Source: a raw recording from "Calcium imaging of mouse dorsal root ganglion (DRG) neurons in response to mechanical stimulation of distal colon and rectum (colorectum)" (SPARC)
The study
The authors image mouse dorsal root ganglia (DRG) kept ex vivo and still connected to the distal colon and rectum, to characterize how colorectal sensory neurons respond to mechanical and chemical stimuli and where in the ganglia they lie.

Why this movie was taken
It is one of many recordings collected to find responding neurons in thoracolumbar and lumbosacral DRGs; it was not picked for what it shows. It is the L1 ganglion of a 23-week male, zymosan group. VGLUT2 sensory neurons express GCaMP6f (brighter when calcium rises); only a small share of a ganglion's neurons serve the colon. The stimulus, read from the file name, is probably graded colorectal distension (15 to 60 mmHg); onset times are not recorded. Widefield; 175 frames, 0 to 34.8 s, one kept in 12, so brief events can be missed. Top: fluorescence as deposited, reduced in size. Bottom: same field, aligned, showing each spot's rise over baseline relative to its surroundings (black none, white 5%), lightly smoothed in space and time; it hides field-wide changes, and focus shifts, movement or debris can light it up. Rings or crescents there when tissue shifts are probably dust. Scale not recorded.

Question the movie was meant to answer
Do any neurons in this ganglion change their calcium signal during the recording, and if so which, when and for how long?

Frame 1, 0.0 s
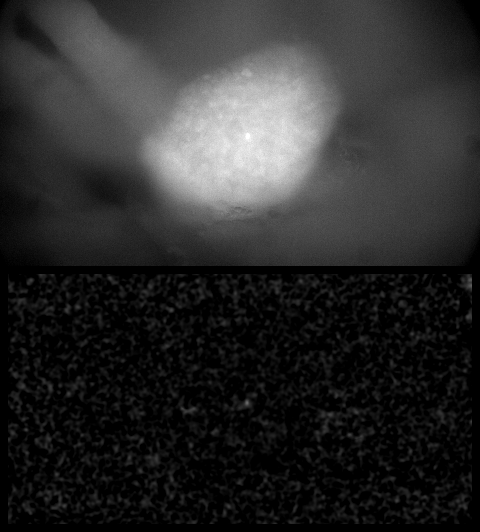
The L1 ganglion holds the cell bodies of sensory neurons whose axons run both to peripheral targets and into the spinal cord; the paler band joining it at one end is probably a nerve or root. Only a few of these neurons serve the colon. When distension stretches the gut wall, mechanosensitive channels in their endings depolarize the membrane, and spikes travel toward the cord. Spikes that invade the cell body open voltage-gated calcium channels, and GCaMP6f in the VGLUT2 neurons brightens, typically fading over a second or so once firing stops. The experiment asks which cell bodies respond to probable graded distension; zymosan, an inflammatory agent, may have sensitized them.

The ganglion now looks essentially quiet. Its general glow combines resting GCaMP6f, out-of-focus cells and tissue autofluorescence, so most cell bodies blend together and only a few stand out near the upper margin. One small, compact spot near the middle is much brighter, and the change map shows only a faint rise there. It could be a neuron with high resting calcium or strong expression, a damaged cell, or debris; a single frame cannot show whether it is active. The faint crescent beside it is probably dust, and no other cell clearly exceeds the noise.

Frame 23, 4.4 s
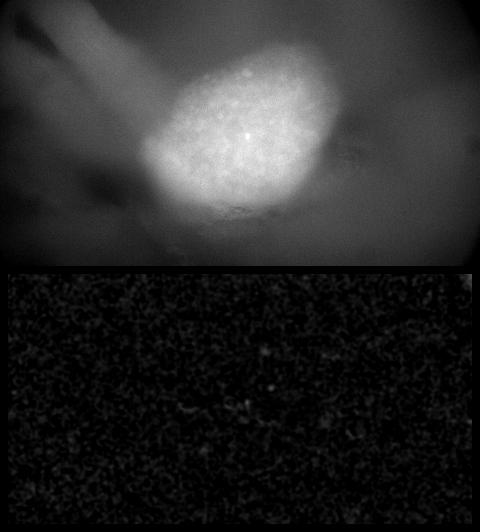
One neuron near the centre of the ganglion has now produced a clear calcium transient. Its compact spot, between the persistently bright one and the ganglion's far upper edge, appears by 1.4 s, is strongest around 2.2 to 3.2 s at about 5% above baseline, and still keeps roughly half of that at 4.4 s. A rise lasting a couple of seconds and then fading in place fits a burst of spikes opening calcium channels in the cell body, followed by pumps and buffers clearing the calcium; the fall is slow enough that some spikes are probably still arriving. Its neighbours stay dark and the ganglion does not move, so a tissue shift is unlikely. Distension could have driven it, but with onset unknown, spontaneous firing is equally possible.

A second spot, in the lower ganglion, flared at 0.8 s and was gone by 1.4 s, perhaps a brief discharge; a weaker trace returns there now. A broader patch nearer the upper margin rises from 3.8 s to a peak at 4.2 s, well above the noise though weak, so another neuron has probably fired briefly. The persistently bright spot shows no transient, and the crescents hold too, which argues against a calcium response in it.

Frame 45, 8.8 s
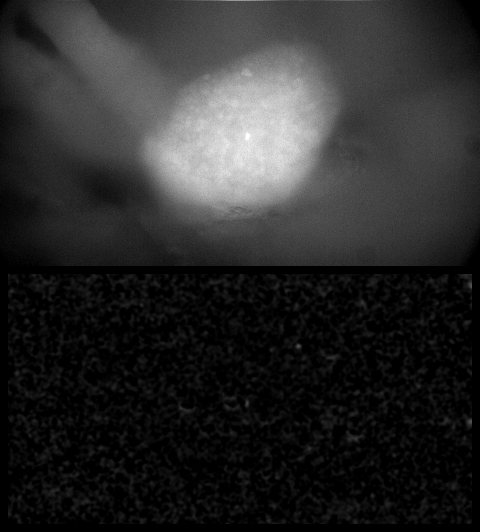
The neuron near the centre of the ganglion has probably fired again. Its spot, beside the persistently bright one, dips to a low around 4.6 to 4.8 s without reaching baseline, strengthens to a second, smaller peak around 5.2 to 5.8 s, is faint by 6.6 s and gone by 7.4 s. Renewed calcium entry before the first load had cleared fits spikes arriving in separate bursts, about 6 s of raised calcium in all. A slowly discharging distension-sensitive afferent could do this, but so could ongoing spontaneous firing.

In the upper ganglion, toward the end away from the nerve, another spot is just visible at 8.0 s and clearer at 8.6 to 8.8 s, perhaps the start of a transient in a second neuron; later frames must show whether it continues. The lower-ganglion site flickers once more at 5.8 s, which makes sporadic firing there more plausible, though still unproven. The upper patch from 4.2 s is gone by 5 s. Most of the ganglion shows no local rise.

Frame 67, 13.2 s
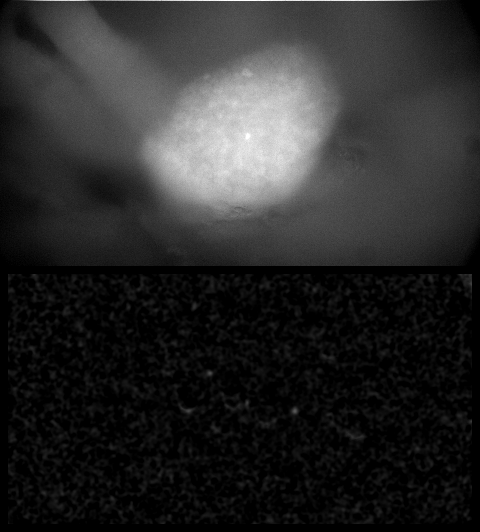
A neuron between the persistently bright spot and the ganglion edge farthest from the nerve has now produced a calcium transient. Its compact signal is absent at 9.6 s, weak at 10.2 s, strongest at 11.0 s, and still present but dimmer at 13.2 s. It has lasted about 3 s so far, with a partial recovery at 12.4 to 12.8 s, so spikes probably kept arriving and reopening calcium channels while the cell cleared its load.

The upper-ganglion site is better read as a second neuron firing intermittently: its signal lapses at 9.6 s, returns to a peak at 10.8 s, is gone by 11.8 s, and is barely visible at 12.4 s. Both cells rise together from about 10.2 s and peak within 0.2 s of each other, which could reflect shared drive such as a distension step, but the upper cell was already firing at 8 to 9 s, the ganglion does not move, and one coincidence without an onset time is weak evidence.

Toward the nerve, a third site rises from about 11.2 s, dips near 12 s, and is level from 12.8 to 13.2 s, possibly another transient in progress. The earlier central neuron shows no clear new event.

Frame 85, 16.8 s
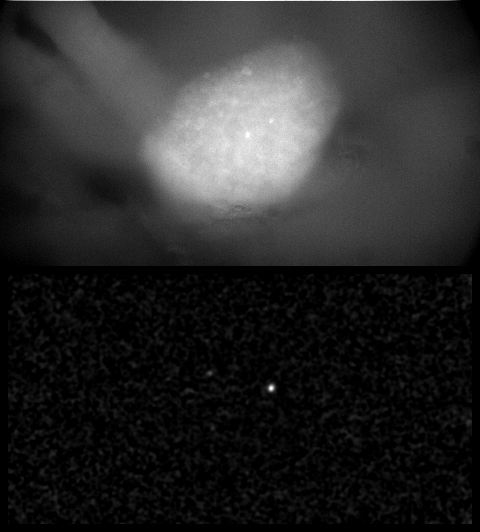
The central neuron that fired between 1 and 7 s has begun a second episode, and this is the strongest signal so far. The same cell body, between the persistently bright spot and the ganglion's far upper edge, is silent through 16.2 s, and by 16.8 s it stands out even in the plain fluorescence, about 7% above baseline. So steep a rise fits a high-frequency burst opening many calcium channels at once. Its neighbours and the bright spot do not change with it, and it reuses a site that has already responded, so drifting debris is unlikely.

From 15.6 s the ganglion also shifts slightly, by a fraction of a cell-body width, toward its upper edge, its first clear movement. If distending the colon tugs on the ganglion, the burst began almost a second after a pressure step; but this cell fired its first episode with no shift at all.

The site toward the nerve is now better supported as an active neuron. It sags at 14.4 s, peaks at 15.0 to 15.4 s, lapses at 16.2 s and returns faintly at 16.8 s, suggesting intermittent firing. The far-edge neuron recovers slightly at 15.0 s, then fades within a second as the ganglion moves, over 5 s of activity in all. A weak spot between the bright spot and the lower ganglion comes and goes at 13.4 to 14.2 s, perhaps another brief discharge.

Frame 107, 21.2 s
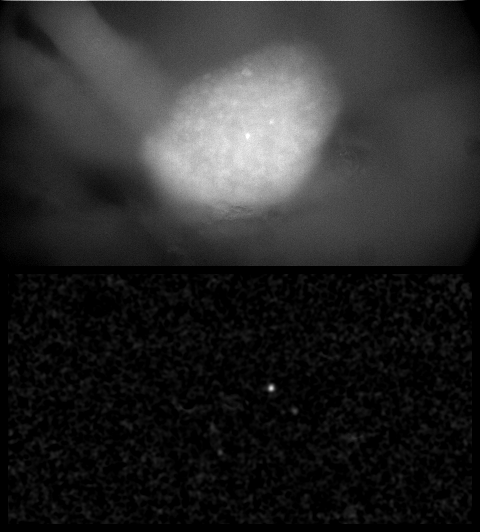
The strongly responding central neuron has kept its calcium high for over 4 s, so it has probably gone on firing after its opening burst. Its cell body stays bright through about 17.8 s, dims gradually to a low near 20.0 s without reaching baseline, then strengthens again by 21.2 s. GCaMP6f alone should fade faster, so a falling spike rate that later picks up is more likely than one burst slowly clearing.

The ganglion holds its small displacement for about 5 s and springs back at 20.4 s. In related work on colon-attached ganglia, distension was given as 5 s pressure steps [PMC6513768], so this may be a step transmitted through the nerve, though nothing here records pressure. The strong responder's timing fits such a step poorly: its signal sags while the shift is held and recovers after it ends. Prolonged spontaneous discharge therefore looks at least as likely as a slowly adapting response.

The far-edge neuron probably restarts, faint at 19.8 s and clearer by 21.2 s. In the lower ganglion, a spot rises from about 19.4 s and is strongest at 20.0 to 20.6 s; it lies several cell widths from the site that flickered early on, so it is a different neuron. The nerve-side neuron falls silent by 17.6 s and flickers only at 20.4 s. Firing thus remains confined to a few scattered cells.

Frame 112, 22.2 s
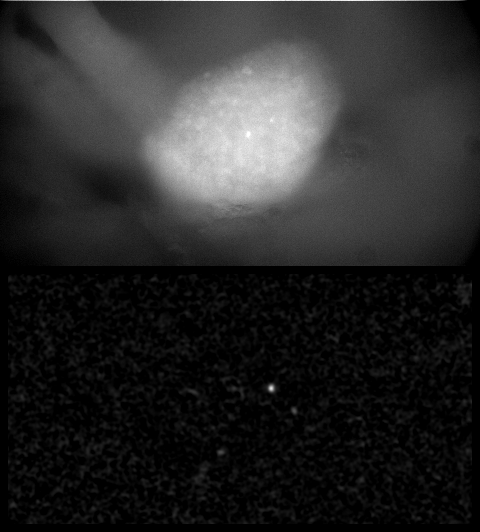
The strongly responding neuron is holding its calcium high, so spikes are probably still arriving fast enough to replace what its pumps and buffers remove. Its signal stays nearly level from 21.2 to 22.2 s, with no second steep rise, so the pickup seen at 21.2 s has become a plateau. That fits steady firing at a moderate rate better than a fresh intense burst: in ganglia of this kind, single spikes stand out up to about 4 Hz and merge into a raised level at 8 Hz [PMC6513768].

The far-edge neuron remains active too, slightly stronger around 21.8 to 22.0 s and then a little weaker. The lower-ganglion cell has kept a weak signal since about 19.4 s, which makes sustained low-rate firing there more likely.

From 21.9 s the ganglion begins a second shift toward its upper edge. All three cells already had raised calcium before it started, so whatever moved the tissue did not switch them on; chance overlap or another shared influence remains possible. As the ganglion shifts, these signals stay fixed to the aligned tissue while the crescents move, which supports real cellular activity in the first and dust in the second.

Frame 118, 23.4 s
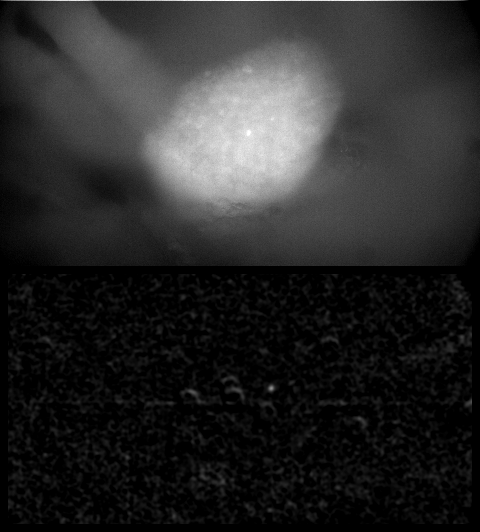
The three active neurons are now losing calcium, so their spike rates have probably dropped and their pumps and buffers are getting ahead of calcium entry. The far-edge cell fades into the noise by about 22.6 s and the lower-ganglion cell by about 23.0 s. The strongly responding neuron ends its plateau and dims steadily, but is still nearly 4% above baseline at 23.4 s, 7 s after this episode began. With the highest load, it would take longest to clear, though some continued firing is also likely.

The decline comes while the ganglion is moving further toward its upper edge, about twice as far as in its first shift, and staying there. If the displacement marks a pressure step, these cells are quietening as the colon is stretched harder, the opposite of a simple distension response. A focus change is an unlikely cause of the fading, because the bright spot and surrounding detail stay as sharp as before. The strengthening crescents are dust left behind by the moving tissue. No new neuron clearly joins.

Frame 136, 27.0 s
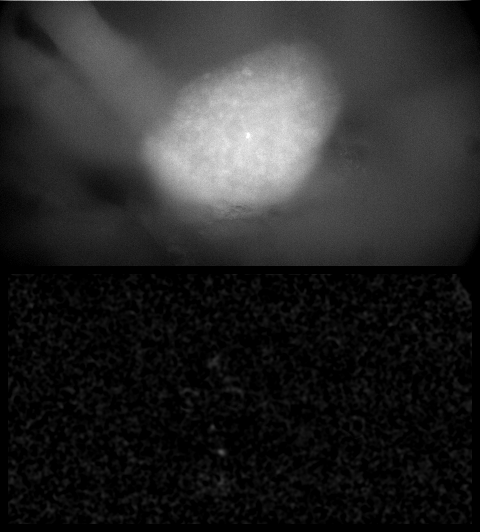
The upper-ganglion neuron away from the nerve, active earlier at 8 to 11 s, has fired another short burst while the strongly responding cell finishes clearing its calcium. Its signal, in the same cell body as before, is only emerging at 23.4 s, clear by 24.0 s, strongest at 24.6 s, weak at 25.4 s and gone by 25.8 s, fitting brief calcium entry and prompt removal. The strong responder dims to a trace near 25 s and reaches baseline by about 27 s, ending roughly 9 s of raised calcium.

The ganglion stays displaced, by about one cell-body width, until 26.8 s and springs back at 27.0 s, a hold of nearly 5 s like the first but larger. Paired holds of growing size would fit rising distension steps, and the upper cell's burst falls inside this one; but it did not fire during the smaller one and fired earlier with no shift, so the link is only suggestive.

The lower-ganglion neuron of 20 to 23 s becomes active again from 26.2 s, peaks at 26.8 s before the tissue returns, and is fading at 27.0 s, so movement is an unlikely cause. A fainter, diffuse rise in the nerve-side upper ganglion persists from 25.8 s but is too weak to call.

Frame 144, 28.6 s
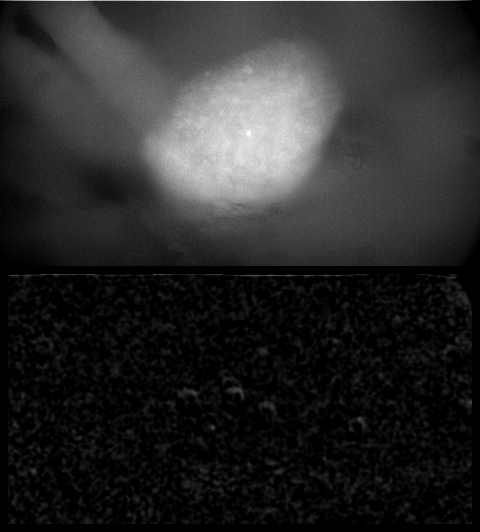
Activity has passed between different neurons, each apparently firing a brief burst and then clearing its calcium. The lower-ganglion cell active at 27.0 s weakens and is gone by 27.6 s. A separate cell, between it and the persistently bright spot but nearer the nerve, is faint at 27.0 s, strongest at 27.6 to 27.8 s, and about half as strong by 28.6 s; it is the site that flickered weakly near 14 s. In the upper ganglion, above the bright spot, another neuron is in the noise at 27.6 s, appears at 27.8 s, peaks at 28.0 s and is faint by 28.6 s. That rapid rise and slower fall fit a short spike burst followed by calcium removal; the same site brightened weakly around 4 s.

Both transients occur while the ganglion is back near its resting place, and both are past their peaks by 28.4 s, before the dust crescents strengthen as the ganglion shifts at 28.6 s, so movement does not explain their fading. The diffuse nerve-side rise also disappears by 27.6 s, leaving it unproven. Such offset bursts, outside the ganglion's displacements, look more like intermittent independent firing than sustained common drive, though different distension thresholds remain possible.

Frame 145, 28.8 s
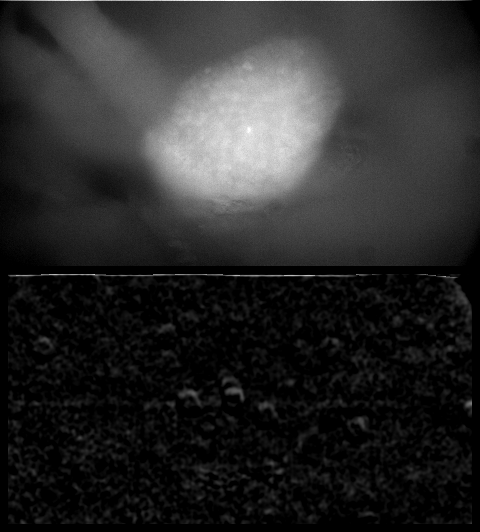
No neuron convincingly starts firing in this 0.2 s; the ganglion itself moves. The whole ganglion, with the persistently bright spot and the cell bodies at its upper margin, shifts together toward its upper edge, in 0.4 s covering more than a cell-body width. This is its third such displacement, after ones of about 5 s beginning near 15.5 and 22 s, and already the largest. Crescents strengthen at the same moment, several of them over tissue outside the ganglion where there are no sensory cell bodies, so they fit fixed dust rather than calcium entry.

The last traces of the upper-ganglion neuron and of the nerve-side lower cell are no longer clearly distinguishable. Both were already fading, so continued calcium removal probably explains this.

A tug from the attached colon or nerve as gut pressure changes could cause such a shift. The sequence, two held displacements of about 5 s and now a third, each larger than the last, fits rising distension steps, which were 5 s long in related work [PMC6513768], better than a random bath or stage disturbance. Without a pressure record this stays an inference.

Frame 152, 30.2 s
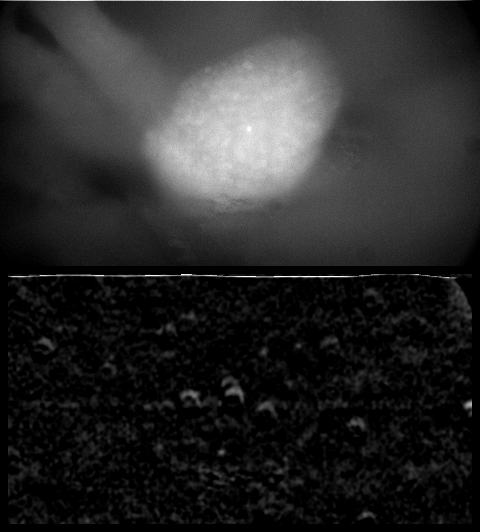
The upper-ganglion neuron away from the nerve has fired another brief burst and is now clearing its calcium. Its compact signal is faint at 29.0 s, clear by 29.2 s, strongest around 29.4 to 29.8 s and down to about half by 30.2 s. Spikes probably opened calcium channels briefly before pumps and buffers took over. It is the cell that fired near 24.6 s, so it gives repeated short bursts rather than sustained discharge. This burst begins within half a second of the ganglion's displacement, and its last one came during the previous displacement, which makes it a better candidate for a distension response than the other cells; its firing at 8 to 11 s without a shift counts against that.

In the lower ganglion, a small spot appears at 29.0 s, lapses by 29.8 s and returns at 30.2 s, consistent with weak intermittent firing of the cell active at 26.8 s. The upper-ganglion cell above the persistently bright spot, last active at 28.0 s, brightens again at 30.0 to 30.2 s. The dust crescents stay strong while these signals rise and fall, so movement is an unlikely cause. No widespread recruitment follows the ganglion's shift: only a few scattered cells fire while it is held.

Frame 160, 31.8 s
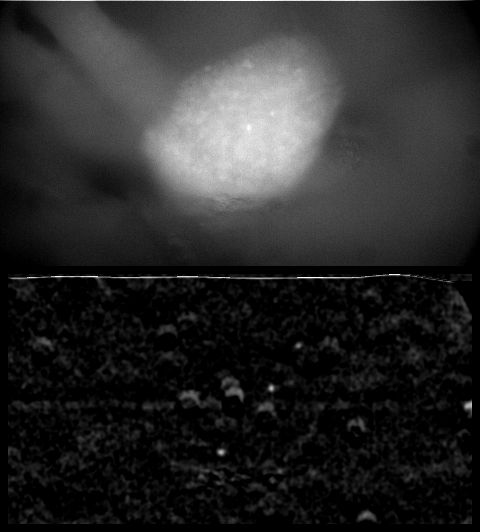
Three separated neurons have risen almost together, the closest coincidence so far. The strong responder is silent through 31.2 s, appears at 31.4 to 31.6 s and by 31.8 s stands out even in the plain fluorescence. This is its third episode, and the onsets, near 1.2, 16.4 and 31.4 s, are each about 15 s apart. The lower-ganglion neuron brightens at 30.4 s, dims to less than half by 31.0 s and returns more strongly from 31.4 s. The upper-ganglion cell away from the nerve, which had nearly settled at 30.6 s, holds a weak signal from 31.0 s and strengthens from 31.6 s.

The dust crescents stay nearly steady, so movement is unlikely to explain these compact rises. The ganglion has been held displaced since 28.8 s, drifting only slowly further, so no new step marks this moment; a common drive would have to act with a delay of almost 3 s or be something else, such as a colonic contraction. The strong responder's similar intervals look more like its own rhythm, since its first onset came with no movement and its second soon after a small one. Intermittently firing cells can also coincide by chance. The cell above the bright spot fades by 30.8 s, ending a weak, brief restart.

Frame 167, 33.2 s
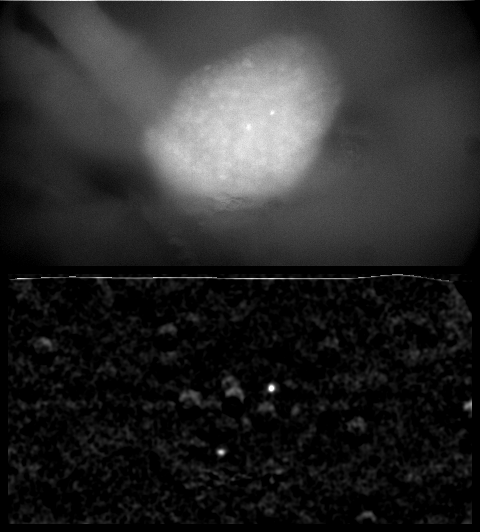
The strong responder and the lower-ganglion neuron are sustaining their calcium, while the third cell has stopped, so the near-synchronous start has split into different firing patterns. The strong responder climbs steeply until about 32.4 s and stays high through 33.2 s, at about 10% above baseline, its largest rise yet, when its cell body rivals the persistently bright spot in plain fluorescence. Its firing probably continues after the opening burst, repeating the burst-then-sustained pattern of its 16.8 s episode; the change map is at its ceiling, but the plain fluorescence shows the same plateau. The lower-ganglion cell holds its strongest signal yet for over a second and is now faintly visible in plain fluorescence, so spikes probably keep replacing the calcium it clears.

The upper-ganglion cell away from the nerve fades from 32.2 s and is nearly gone by 33.0 s, as after a short burst, although the ganglion is still held displaced. A common drive exciting slowly and rapidly adapting afferents would fit, but so would independent firing. The far-edge neuron's site shows a faint rise by 33.2 s, too weak to call a restart.

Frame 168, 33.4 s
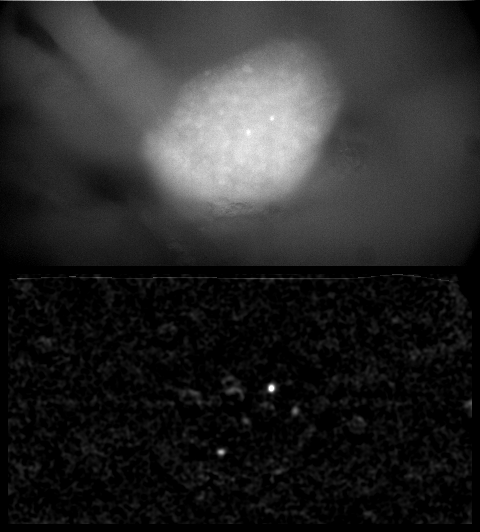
The ganglion has swung back, away from its upper edge, while the neurons that were firing keep their calcium raised. This ends its third displacement, which was held for nearly 5 s and reached about two cell-body widths. The dust crescents fade as the tissue returns, but the strong responder stays bright in the same cell body. Its signal therefore does not depend on the tissue's position, and spikes are probably still arriving 2 s after this episode began.

The far-edge neuron's site, too weak to call at 33.2 s, is now a clearer compact spot. It strengthens as the motion-linked signals weaken, so renewed calcium entry is more likely than an artefact, though it needs to persist to confirm a restart. This cell was also active alongside the strong responder and a lower-ganglion cell around 21 to 22 s, which modestly favours a shared drive without excluding chance.

The lower-ganglion neuron dims slightly. Surrounding detail stays as sharp as before, so its firing is probably slowing. The rapid return looks like a tug relaxing, probably as a distension step ends, given the earlier holds of similar length; if so, the strong responder fires on regardless, and the far-edge cell brightens as pressure falls.

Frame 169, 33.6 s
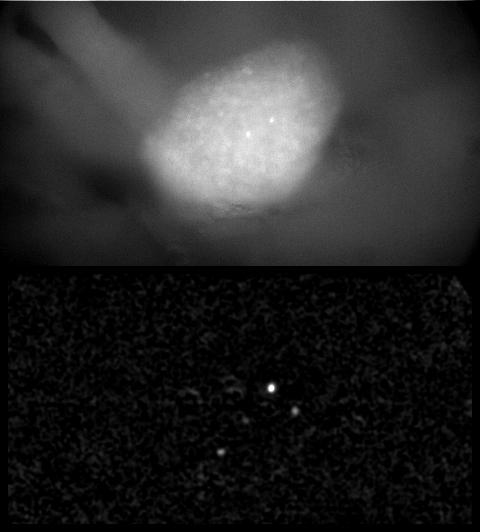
The strong responder is still firing, while the lower-ganglion neuron is probably slowing down and clearing its calcium. The strong responder's change signal stays at the map's ceiling, about 2 s into this episode, and its plain fluorescence holds about 10% above baseline, so spikes are probably still replacing what its pumps remove. The lower-ganglion cell dims again in the same place.

The far-edge neuron strengthens slightly, while the crescents weaken further as the ganglion keeps drifting back. This persistence makes a real restart more likely than at 33.4 s. One cell fading as another rises also argues against a shared focus change, and suggests different adaptation or independent firing.

A faint spot between the lower cell and the persistently bright one is fading, too weak to call activity.

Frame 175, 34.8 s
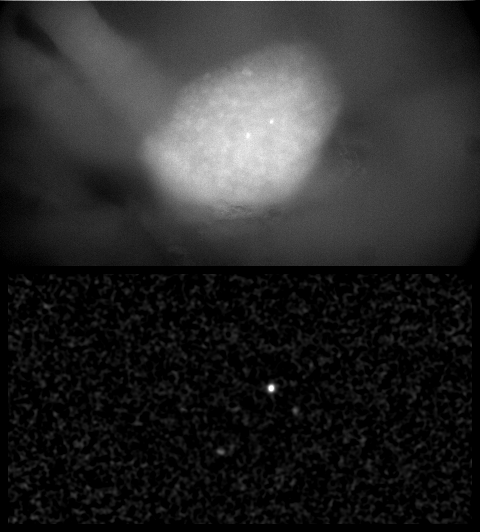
The strong responder is still firing as the recording ends, more than 3 s into its third episode, so its full duration is unknown. Its cell body stays at the change map's ceiling, while its plain fluorescence slips slightly, from nearly 11% to between 9 and 10% above baseline, so its spike rate may have begun to ease. The lower-ganglion neuron clears most of its calcium by 34.4 s, then brightens weakly from 34.6 s, probably as a few new spikes arrive; the last frame is noisier, so this restart is tentative. The far-edge neuron dims until about 34.2 s but holds a weak signal to the end, which now makes its restart convincing.

The dust crescents have vanished while these signals remain, so tissue movement does not explain them. Overall, a few scattered neurons fired, most in bursts of a second or a few, and one in three prolonged episodes starting about 15 s apart. The ganglion's three held displacements, each larger than the last, probably mark distension steps, and most firing, including that of the strong responder, does not follow them. Ongoing spontaneous activity is therefore the simpler reading for most cells, but it cannot be settled without a pressure record.

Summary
The L1 ganglion holds sensory cell bodies whose axons run to peripheral targets and the spinal cord. When spikes invade a cell body, calcium channels open and GCaMP6f brightens; pumps and buffers then return it toward baseline. Most of the ganglion showed no local rise throughout. A few scattered neurons fired, usually for a second or a few. One central cell, the strong responder, had three prolonged episodes: 1.2–7 s, 16.4 s to about 25 s with a dip near 20 s, and from 31.4 s to the end. Its peaks grew from about 5 to 8 to nearly 11% above baseline. The far-edge cell was active at about 10–15.6 s, weakly at 20–22.4 s, and from 33.2 s; the nerve-side cell at about 11–17 s; the upper cell away from the nerve at 8–11.4, 23.6–25.6 and 29–33 s; and a lower cell weakly from about 19.5 s, most strongly at 31.4–34 s. Other sites gave brief bursts. The ganglion was displaced and released three times, at 15.6–20.4, 22–27 and 28.6–33.4 s, each time farther, without widespread recruitment.

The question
The movie answers this partly. Neurons clearly did change their calcium: the strong responder, dark at 0 and 27.0 s, is unmistakable at 16.8 and 34.8 s, even in plain fluorescence. The lower, far-edge, upper and nerve-side cells are convincing in the change map; other sites are probable. Durations range from under a second to about 9 s, and the final episode is cut off. Brief events may be missed between kept frames. The displacements probably mark distension steps: each lasts nearly 5 s, as in the 5 s steps of related work [PMC6513768], and similar holds recur in other distension recordings of this ganglion. On that reading most firing is not locked to distension. The strong responder began with no displacement, then about 0.8 s and 2.8 s into two others, and faded during the second. Only the upper cell tended to fire during displacements, the second and third, and it too fired without one. Pressure and colonic projection are not recorded, so neither a distension response nor a colonic target is proved.

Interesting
1. The strong responder's three onsets are about 15 s apart, unlike the roughly 6.5 s spacing of the displacements. This suggests ongoing bursting, perhaps promoted by inflammation; spontaneous activity in inflamed preparations is known from other ganglia [PMC11017743]. I am confident that it is one cell, less so of a rhythm, because three onsets are few and in a shear recording of this ganglion the same site does not repeat every 15 s. Longer recordings without distension, and local anaesthetic on the nerve, would test whether the spikes arise in the periphery.

2. The strong responder, far-edge and lower-ganglion cells were active together around 21–22 s and again, more loosely, near 33 s. They were already active before the second displacement began. Coupling through satellite glia, increased after colonic inflammation in mouse ganglia [PMC4602093], is a guess, and two overlaps may be chance. Comparison with time-shuffled activity, then gap-junction block, would test it.

3. The persistently bright spot never clearly changed, although cells nearby fired; its brightest part is at the display's ceiling, which could hide small rises. It could be a quiet neuron with high reporter expression, a damaged calcium-loaded cell, or debris. A viability dye, a neuronal marker and a brief high-potassium challenge would distinguish them.

